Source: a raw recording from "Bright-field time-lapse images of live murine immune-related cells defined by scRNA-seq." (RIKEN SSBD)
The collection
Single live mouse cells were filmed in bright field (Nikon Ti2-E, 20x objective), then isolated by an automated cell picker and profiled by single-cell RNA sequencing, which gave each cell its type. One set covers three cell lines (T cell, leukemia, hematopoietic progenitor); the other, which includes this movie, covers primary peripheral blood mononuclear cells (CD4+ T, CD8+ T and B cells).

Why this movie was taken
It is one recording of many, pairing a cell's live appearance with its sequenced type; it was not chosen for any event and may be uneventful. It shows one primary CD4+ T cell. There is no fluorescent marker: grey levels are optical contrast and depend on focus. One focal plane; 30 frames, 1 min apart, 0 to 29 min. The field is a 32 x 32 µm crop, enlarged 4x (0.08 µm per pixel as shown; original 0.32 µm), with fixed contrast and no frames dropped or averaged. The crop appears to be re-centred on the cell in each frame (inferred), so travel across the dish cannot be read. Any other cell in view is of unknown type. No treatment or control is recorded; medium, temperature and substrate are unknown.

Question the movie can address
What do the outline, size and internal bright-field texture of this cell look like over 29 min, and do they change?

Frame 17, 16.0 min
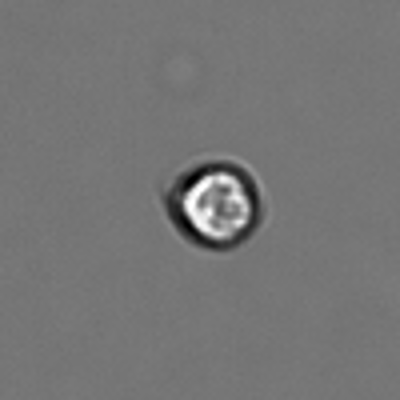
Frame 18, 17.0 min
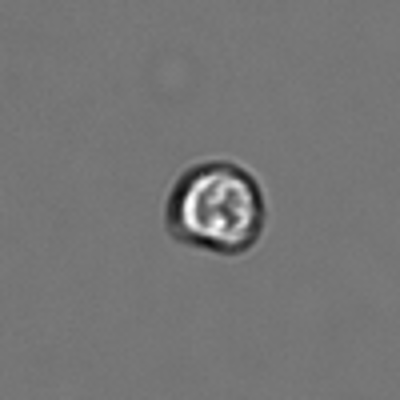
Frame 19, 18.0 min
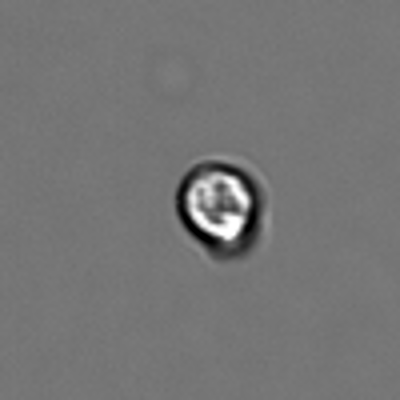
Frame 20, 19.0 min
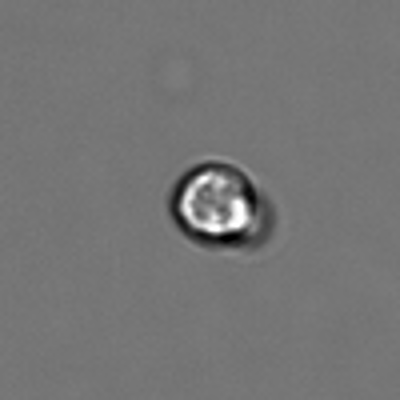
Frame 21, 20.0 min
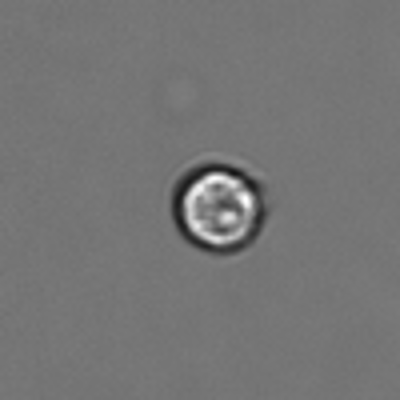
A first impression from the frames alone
The protrusion site may circle the cell twice in the same direction, like circus movement. Seen: counterclockwise in the image, the soft or protruding site runs left flank (16 min), lower left (17), bottom (18), lower right (19), right flank with two tiny corners (20), upper right (21). It then repeats from the left: left spout (22), lower-left shoulder (23), lower-right corner (24), softer right to upper-right rim (25). The notes stop the sequence at 19 min and treat the 22 min spout as an exception; it could instead start a second lap, giving about 6 min per lap. Known: some blebbing cells, with weak membrane-cortex attachment, show a hyaline bulge that travels round the periphery as new cortex forms at one edge while the other tears. Inference: this rounded primary CD4+ T cell may have such a travelling cortical weakness. Caution: the step from 21 to 22 min is much larger than the others, the 23 and 25 min sites are faint, and sampling at 1 min can alias unrelated blebs into an apparent rotation.

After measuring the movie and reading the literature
A bulge that moved round, second lap unproven
In one blood T cell out of six cells examined, a bulge moved in one direction along the lower edge for about four one-minute pictures, but a second lap could not be shown or ruled out, and the cell's interior pattern also turned that way for part of the time.

Two tests the two-lap claim needs could not be met. Frames a few seconds apart, with membrane and actin markers, do not exist, so continuity and cortical tearing are untested. And the shuffle test on the second lap alone has only 7-25% power, so its null result cannot refute that lap.

What is seen is modest: in one CD4+ T cell, a bulge appears at the left or lower left at 16-17 min and moves through bottom to lower right at 18-19 min. Raw outline maxima continue forward, 9 of 9 steps, to 25 min. The longest run is unusual against shuffled frames (p=0.018), and the best ten-frame window survives look-elsewhere (p=0.028). Outer-ring contrast also favours direction (z about 3).

Other measurements disagree. Detrending cuts the longest run to 5 (p=0.585). Rim contrast, suggested by the first reader, shows no direction (z=-0.7). Winding over nine steps is ordinary in every metric (p=0.11-0.34). Five of ten sites are smaller than the 90th percentile of quiet frames, and removing frames 18-20 leaves z=0.36. Isolated p values of 0.01-0.05 also occur in other movies without circling.

The interior pattern turns as well. From 22 to 26 min it steps by +30, +25, +20 and +60 degrees with good correlation, and a direct comparison over four minutes gives +135. Masking the bulge supports the first two steps but not clearly the next two. During the first lap interior and margin turn by similar amounts, which would leave one bulge fixed on a turning cell, yet this is ambiguous once the bulge is masked, and coupling over the window is absent (p=0.79). In the second sequence the margin outruns the interior. A B cell also gave a directional interior result of opposite sign (p=0.006), though with no well-correlated steps, so turning is not shown to be particular to this cell. Nucleus and whole-cell turning cannot be separated.

Re-centring and enlargement could shift faint sites but not make the large bulge. One-minute sampling matters more: blebs in Arp3-depleted mouse T cells expand in 19 s and retract in 32 s (PMC7028084). If these are similar, successive frames can show different blebs.

None of five other cells shows sustained circling. The record reports no such event and no paper was found. Protrusions circling a perimeter are known in other cells (PMC3914813).

My judgement: irregular protrusions with a brief neighbourly bias and some turning, about 60%; a bulge carried by a turning cell, 20%; a single partial travelling bulge, 10%; two-lap circus movement, 8%.

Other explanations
1) Cell turning that carries a cell-fixed bulge, about 20%. For: interior +50, +40, +50 against margin +35, +85, +40 at 16-19 min would hold the bulge at 155-200 deg in the cell's frame. Against: the 19-20 min interior step is +50, -45 or +55 depending on the region; masking removes the agreement; margin and interior steps are not coupled (p=0.36 all, 0.79 in window, 6 of 9 same sign); at 22-25 min the margin moves 245 deg, the interior 75.
2) Two-lap circus movement (travelling membrane-cortex detachment), about 8%. For: order of sites, best window p=0.028. Against: no positive evidence for lap 2 (though low power), rim map not directional, no continuity resolved.
3) One partial travelling bulge, 16-19 min only, about 10%. For: lap 1 p=0.033. Against: rests on three frames.
4) Focus, segmentation or display artefact for everything, about 2%: excluded by eye for frames 18-20, possible for the faint sites.

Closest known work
Nearest opened: PMC7028084, rounded blebbing mouse T cells after Arp3 knockdown; expansion 19 s, retraction 32 s; no blebs in control CTLs. Same: rounded mouse T cell, transient protrusions in bright field. Differs: knockdown CD8+ effector cells; no circling in the passages read.
PMC3914813 (opened): model paper that cites lateral waves round spreading cells and a lamellipodium circling a Drosophila cell after PAK3 depletion. Same: protrusion travelling round a perimeter. Differs: adherent lamellipodia.
PMC11378911 (opened): Rho waves and edge retraction in adherent endothelial cells.
PMC4632591 (opened): bleb-retraction model, no match for circus or travelling blebs.
PMC12387757 (not opened): nuclear rotation in single epithelial cells.
Circus movement itself is established knowledge, recalled and not read here. Left as new: only a possible ordered bulge sequence in an unperturbed primary CD4+ T cell, n=1, unproven.

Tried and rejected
Rim-contrast map: no direction. In-window shuffles (p=0.003-0.03) not relied on because the window came from the pattern. Treating the second lap's p=0.74 as a refutation: withdrawn, since a check shows 7-25% power. Rigid rotation over the whole movie: closure poor outside frames 22-26 and masking changes the answer. The speck above the cell is too faint to measure cell travel. Pixel processing: re-centring per frame and 4x enlargement cannot create the 18-19 min bulge, but centring error and sub-pixel interpolation can shift faint sites; 2-px centre jitter left 60-87% of interior estimates within 25 deg for most steps in frames 17-27 (57% at 20-21 min). No averaging or dropped frames; 1-min sampling can alias a backward or unrelated bleb into a forward step. Searches at checks were refused, none left.

